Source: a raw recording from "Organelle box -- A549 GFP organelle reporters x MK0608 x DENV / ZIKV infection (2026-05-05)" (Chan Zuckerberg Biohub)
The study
Live A549 human lung adenocarcinoma cells carry one GFP organelle marker (SEC61B, TOMM20 or G3BP1) and one mCherry virus reporter. Wells are uninfected or infected with dengue or Zika virus, with DMSO (vehicle) or MK-0608, an inhibitor of viral genome replication.

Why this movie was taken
It is one of 10 fields of well G4 (Zika virus, DMSO) in a collection comparing infection and drug arms; uninfected DMSO (G2) and uninfected MK-0608 (G3) wells were filmed with the same marker. Nobody chose it for what it shows. Four panels of one field: top left, GFP-G3BP1 (stress granule marker); top right, label-free phase, one plane; bottom left, mCherry pAL17 (ZIKV translocation sensor); bottom right, merge, GFP green and mCherry magenta. By general knowledge, not the record, such sensors are anchored in the endoplasmic reticulum and designed to enter the nucleus when cut by viral protease. Only 4 frames, at 0, 6, 12 and 18 h after the first; filming began a few hours after virus was added, dose not given. Spinning-disk confocal, 0.353 µm per pixel. GFP is a maximum projection that may miss some cell depth; fluorescence has gamma 0.7 and may saturate. No bleaching, drift or focus correction. Cells can move, divide or detach unseen between frames.

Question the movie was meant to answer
Do the distributions of G3BP1 and the virus sensor, and the cells' appearance, change over 18 h in this Zika-infected well, and if so in which cells and when?

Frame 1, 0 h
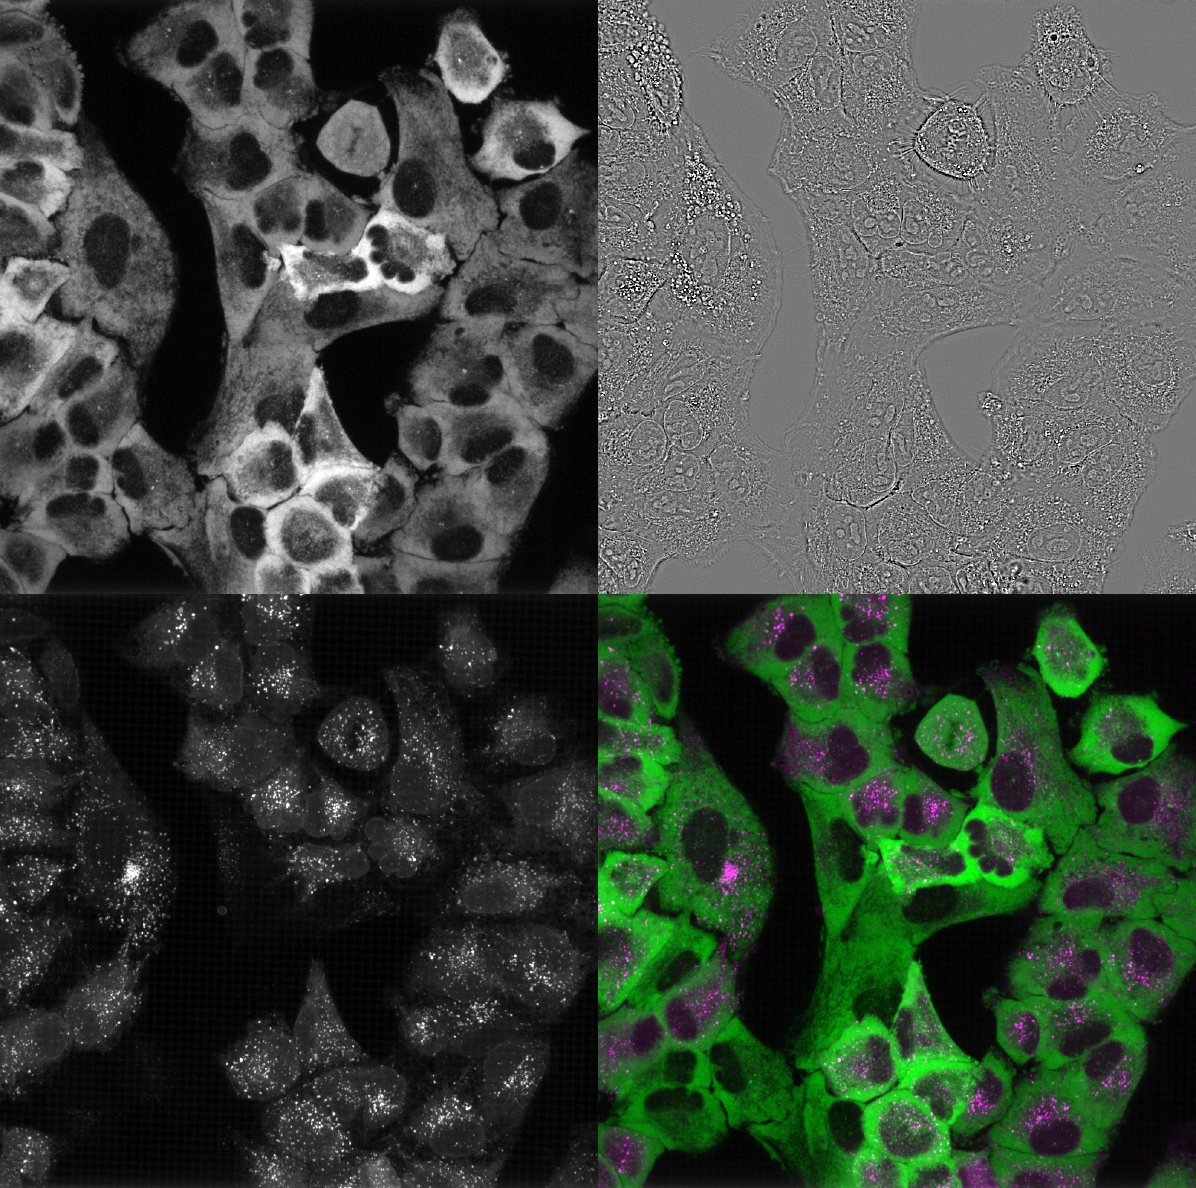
These A549 cells form a patchy epithelial sheet in which G3BP1 serves as a readout of stress and the sensor as a readout of infection. G3BP1 is an RNA-binding protein that is normally dispersed in the cytoplasm. When translation initiation stalls, it condenses with untranslated mRNA into stress granules, and work elsewhere shows that flaviviruses often suppress this response. Zika translates its polyprotein at the endoplasmic reticulum, where its NS2B-NS3 protease should cut the sensor and free mCherry to enter the nucleus. With only DMSO present, genome replication is not drug-blocked, so the film asks which cells reach that point.

At this hour the cells look unstressed and show no clear protease activity. G3BP1 fills the cytoplasm smoothly and is excluded from nuclei, with no convincing granules; its varied brightness probably reflects reporter expression and cell thickness. The sensor sits mainly in perinuclear puncta, perhaps mCherry collecting in lysosomes, while nuclei carry only a faint signal. Several cells, including the broad central one, have almost no sensor and could be infected without reporting it. One rounded cell is in mitosis: G3BP1 pervades it except for a central bar, probably the metaphase chromosomes. Infection may already be under way, but neither marker reveals it yet.

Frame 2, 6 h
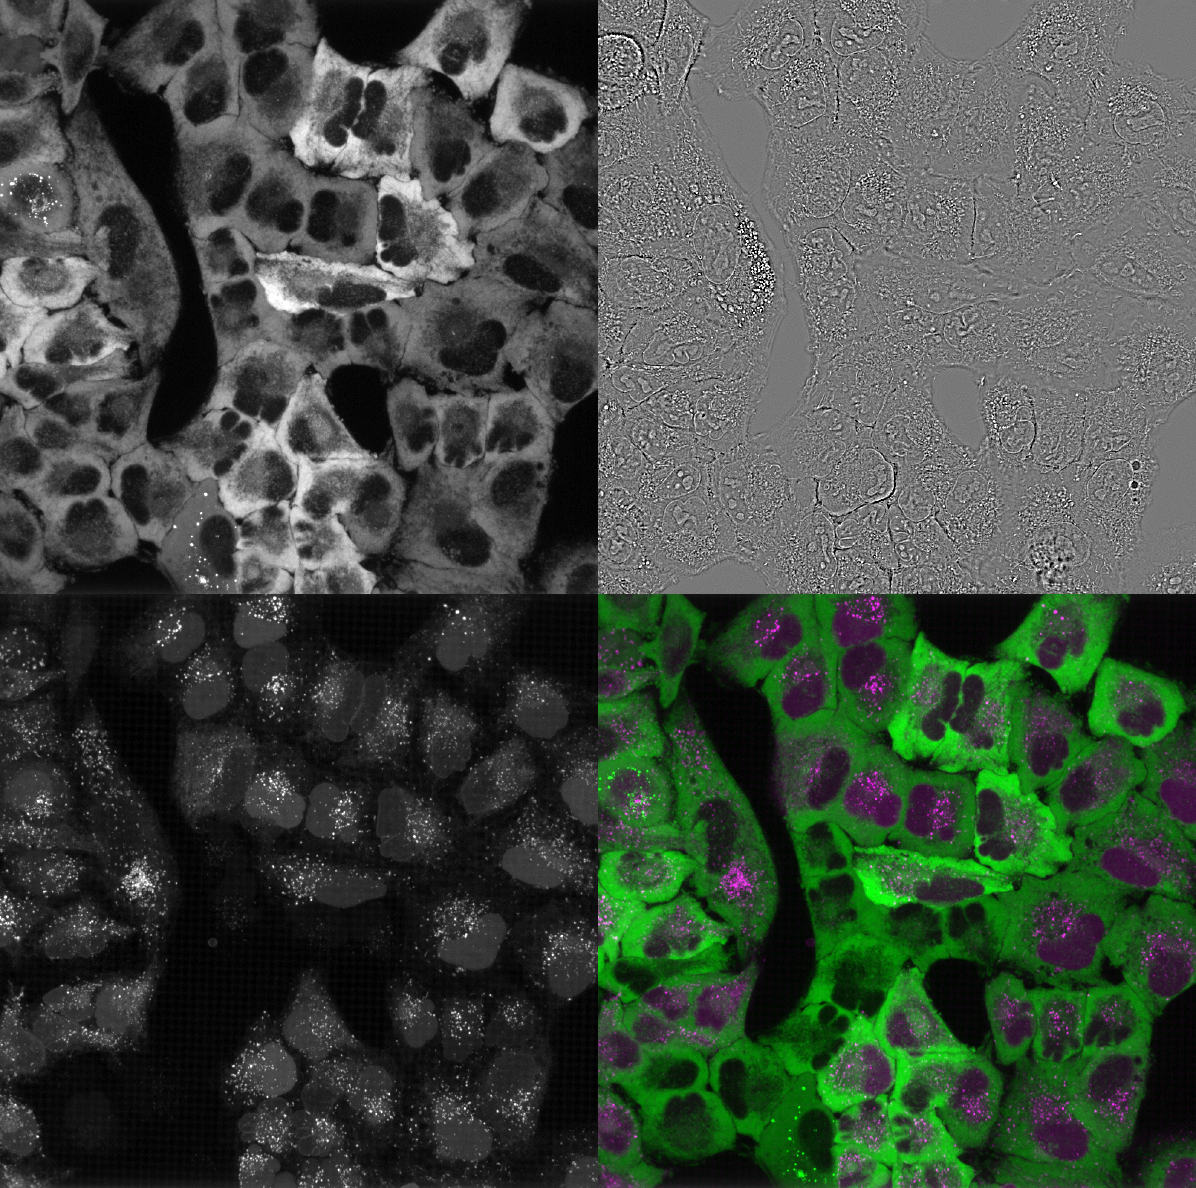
Zika protease has probably become active in many cells over these six hours. The sensor now stands out evenly in numerous nuclei, including those along the top and right of the sheet, as expected if NS2B-NS3 cuts it and frees mCherry. Outside the puncta, nuclei were about as bright as the nearby cytoplasm at the start; now about four in ten are more than twice as bright. Uninfected wells filmed alongside stay near parity, so rising expression or leakage is an unlikely cause. The timing fits a similar sensor in dengue-infected cells, which entered nuclei from about 8 h after infection (PMC9640912). Perinuclear puncta persist. The response is uneven: the large cell at the left gap edge keeps a dark nucleus, so it may be uninfected, at an earlier stage or a poor reporter.

Most cells with sensor-filled nuclei keep G3BP1 diffuse, so infection is not triggering widespread granule assembly. Two cells now hold bright G3BP1 foci, probably stress granules from stalled translation initiation. One carries sensor in its nucleus, but the other has almost none, so its infection status is unknown.

The sheet is still growing as cells spread into open space. Where the mitotic cell stood, two mirror-image nuclei now lie in flattened, G3BP1-bright cytoplasm, probably its daughters, though the division itself was not filmed.

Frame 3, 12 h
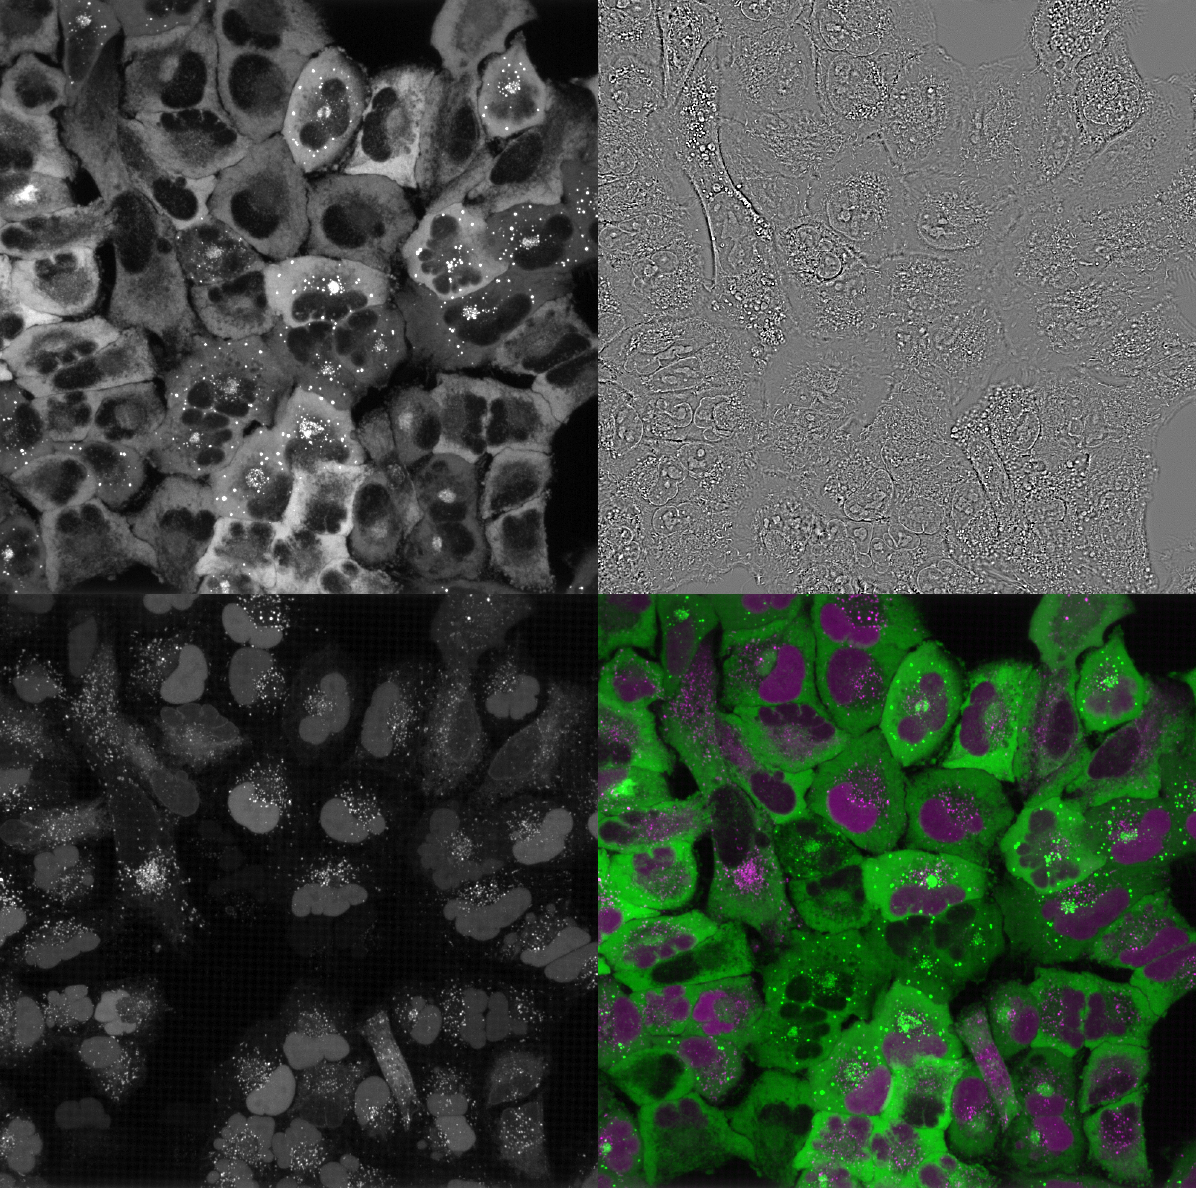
G3BP1 condensation has now spread to roughly sixteen to eighteen cells, so in these cells the diffuse state did not last; most others still keep G3BP1 diffuse. Uninfected wells show no such spread, which ties it to infection. Many of these cells pair scattered round foci with a dense cluster beside an indented or lobed nucleus. The scattered foci are probably stress granules. The clusters could be G3BP1 gathering at the viral replication compartment: in other Zika-infected cells G3BP1 copurifies with replication complexes (PMC6613768), and the compartment builds up beside the nucleus and bends it into a bean shape (PMC8699624). Without a viral RNA stain this is a guess, and some nuclei were already lobed at 6 h.

Sensor is brighter in many nuclei, and about two-thirds are now more than twice as bright as the nearby cytoplasm, consistent with continued protease cleavage. The two readouts still do not match cell by cell. Two central cells with strongly filled nuclei lack obvious foci, whereas several sensor-poor neighbours have many and may be infected without reporting it. The large left cell still has a dark nucleus and diffuse G3BP1.

The sheet has nearly closed its internal gaps, so cell spreading continues despite this stress. One sensor-poor cell with foci looks raised and vesiculated in phase, perhaps an early sign of damage.

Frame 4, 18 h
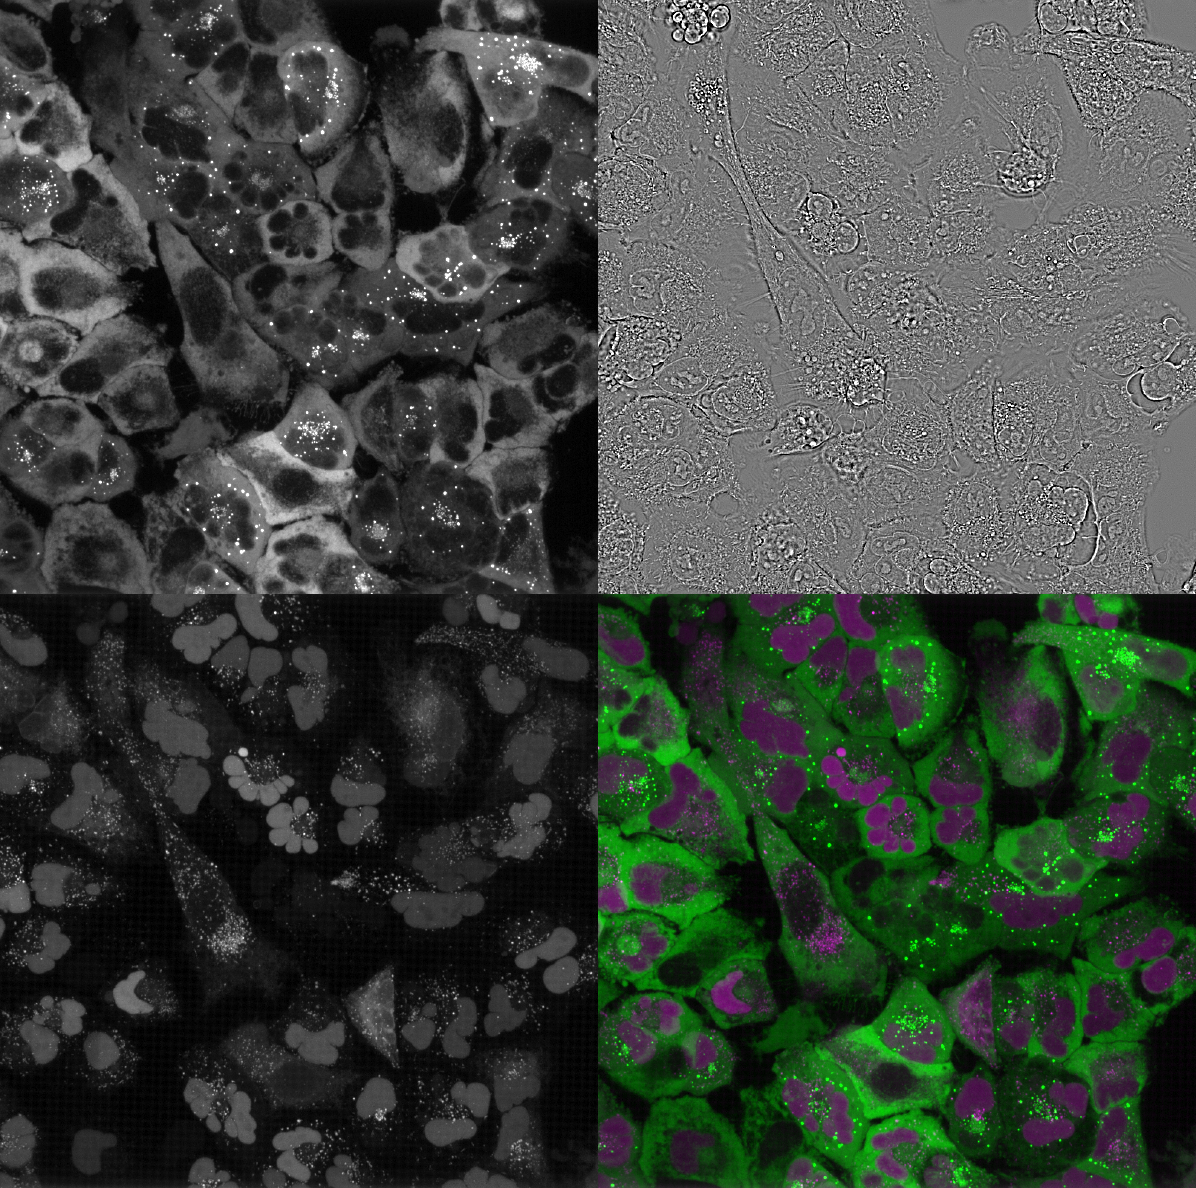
Infected cells have probably moved into a late stage, with most of the free sensor now in nuclei: about eight in ten measured nuclei are more than twice as bright as their surroundings. G3BP1 foci occur in more cells too, roughly twenty to twenty-five. Many nuclei form rosettes or arcs of lobes around a cytoplasmic centre, where G3BP1 foci often cluster. A Zika replication compartment pressing on the nucleus would explain this, but lobed nuclei are also common in the uninfected wells, so lobing alone is not evidence of infection. The G3BP1 clusters in the hollow are the more telling feature.

Lobing does not require granules: a compact central cell has a rosette nucleus brightly filled with sensor but smooth G3BP1, while sensor-poor neighbours show lobes and foci, so the sensor probably misses some infections.

The large left cell, apparently the same one, has elongated and moved, yet it keeps a smooth oval, sensor-dark nucleus and diffuse G3BP1, which makes it a good candidate for an uninfected cell.

G3BP1-dark spaces between cells have widened, but bare substrate has not increased in phase; thin cell margins and vacuolated, clumped bodies lie in some of them. Such bodies are rare in the uninfected wells. Some cells are therefore probably dying and losing cytoplasmic G3BP1 rather than the sheet simply reopening. In neural progenitors Zika also induces vacuoles typical of paraptosis (PMC9555206).

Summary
Zika virus translates its polyprotein at the endoplasmic reticulum, where viral protease should free the sensor's mCherry to enter the nucleus. G3BP1 reports a separate event, condensing when translation initiation stalls and untranslated mRNA accumulates. At 0 h, G3BP1 was smoothly cytoplasmic and the sensor was mostly punctate, with nuclei no brighter than nearby cytoplasm. By 6 h, sensor stood out in many nuclei, but only two cells had clear G3BP1 foci. By 12 h, roughly sixteen to eighteen cells had foci, often scattered ones plus a cluster beside a deformed nucleus. By 18 h, roughly twenty to twenty-five had foci, and many nuclei were lobed or rosette-shaped around cytoplasmic centres, perhaps pressed by viral replication compartments. The population thus moved from sensor release to widespread condensation, with cells differing in timing. The sheet spread through 12 h. At 18 h G3BP1-dark spaces widened without more bare substrate in phase, and vacuolated, clumped bodies suggest that some cells were dying.

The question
Yes, all three changed, and comparison with uninfected wells ties two of the changes to infection. The median ratio of sensor in nucleus to nearby cytoplasm rose from about 1 at 0 h to 1.7, 2.8 and 4.1 at 6, 12 and 18 h; in three uninfected fields it stayed near 1. G3BP1 foci were rare at 6 h and common at 12 and 18 h, in both sensor-positive and sensor-poor cells, with no such rise in the uninfected fields. A second Zika field of this well behaved similarly. Nuclear lobing is less informative: one cell was clearly lobed at 0 h, and lobed nuclei are common in uninfected wells. Vacuolated bodies at 18 h were rare in those wells. The large left cell, apparently the same one throughout, kept a sensor-dark nucleus and diffuse G3BP1. Six-hour gaps prevent reliable tracking of most cells, each condition is a single well, and only a viral stain would show which sensor-poor cells are infected.

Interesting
1. Rosette nuclei surround G3BP1 clusters in many 18 h cells. In other Zika-infected cells the compartment beside the nucleus makes it bean-shaped (PMC8699624), but these A549 cells also have lobed nuclei without virus, so infection may only exaggerate or occupy existing folds. I am confident of the association in space, but not of the cause. Staining for double-stranded RNA, NS3, lamin and microtubules, and comparison with MK-0608-treated infected cells, would test it.

2. Sensor release and G3BP1 condensation are uncoupled: a compact central cell at 18 h has bright sensor in a rosette nucleus but smooth G3BP1. The virus may suppress granules in some cells, or granules may come and go between frames. I am moderately sure of the mismatch. Imaging every 10 minutes with a translation reporter, followed by viral RNA staining, would separate these.

3. G3BP1 takes different forms: scattered round foci, perinuclear clusters and, in a few cells at 12 and 18 h, a smoother compact patch beside the nucleus. These may be stress granules and G3BP1 recruited to viral membranes, since G3BP1 copurifies with Zika replication complexes (PMC6613768). That is tentative in a projection. Cycloheximide should dissolve classical granules, and staining for eIF3, PABP and NS3 would identify the others.

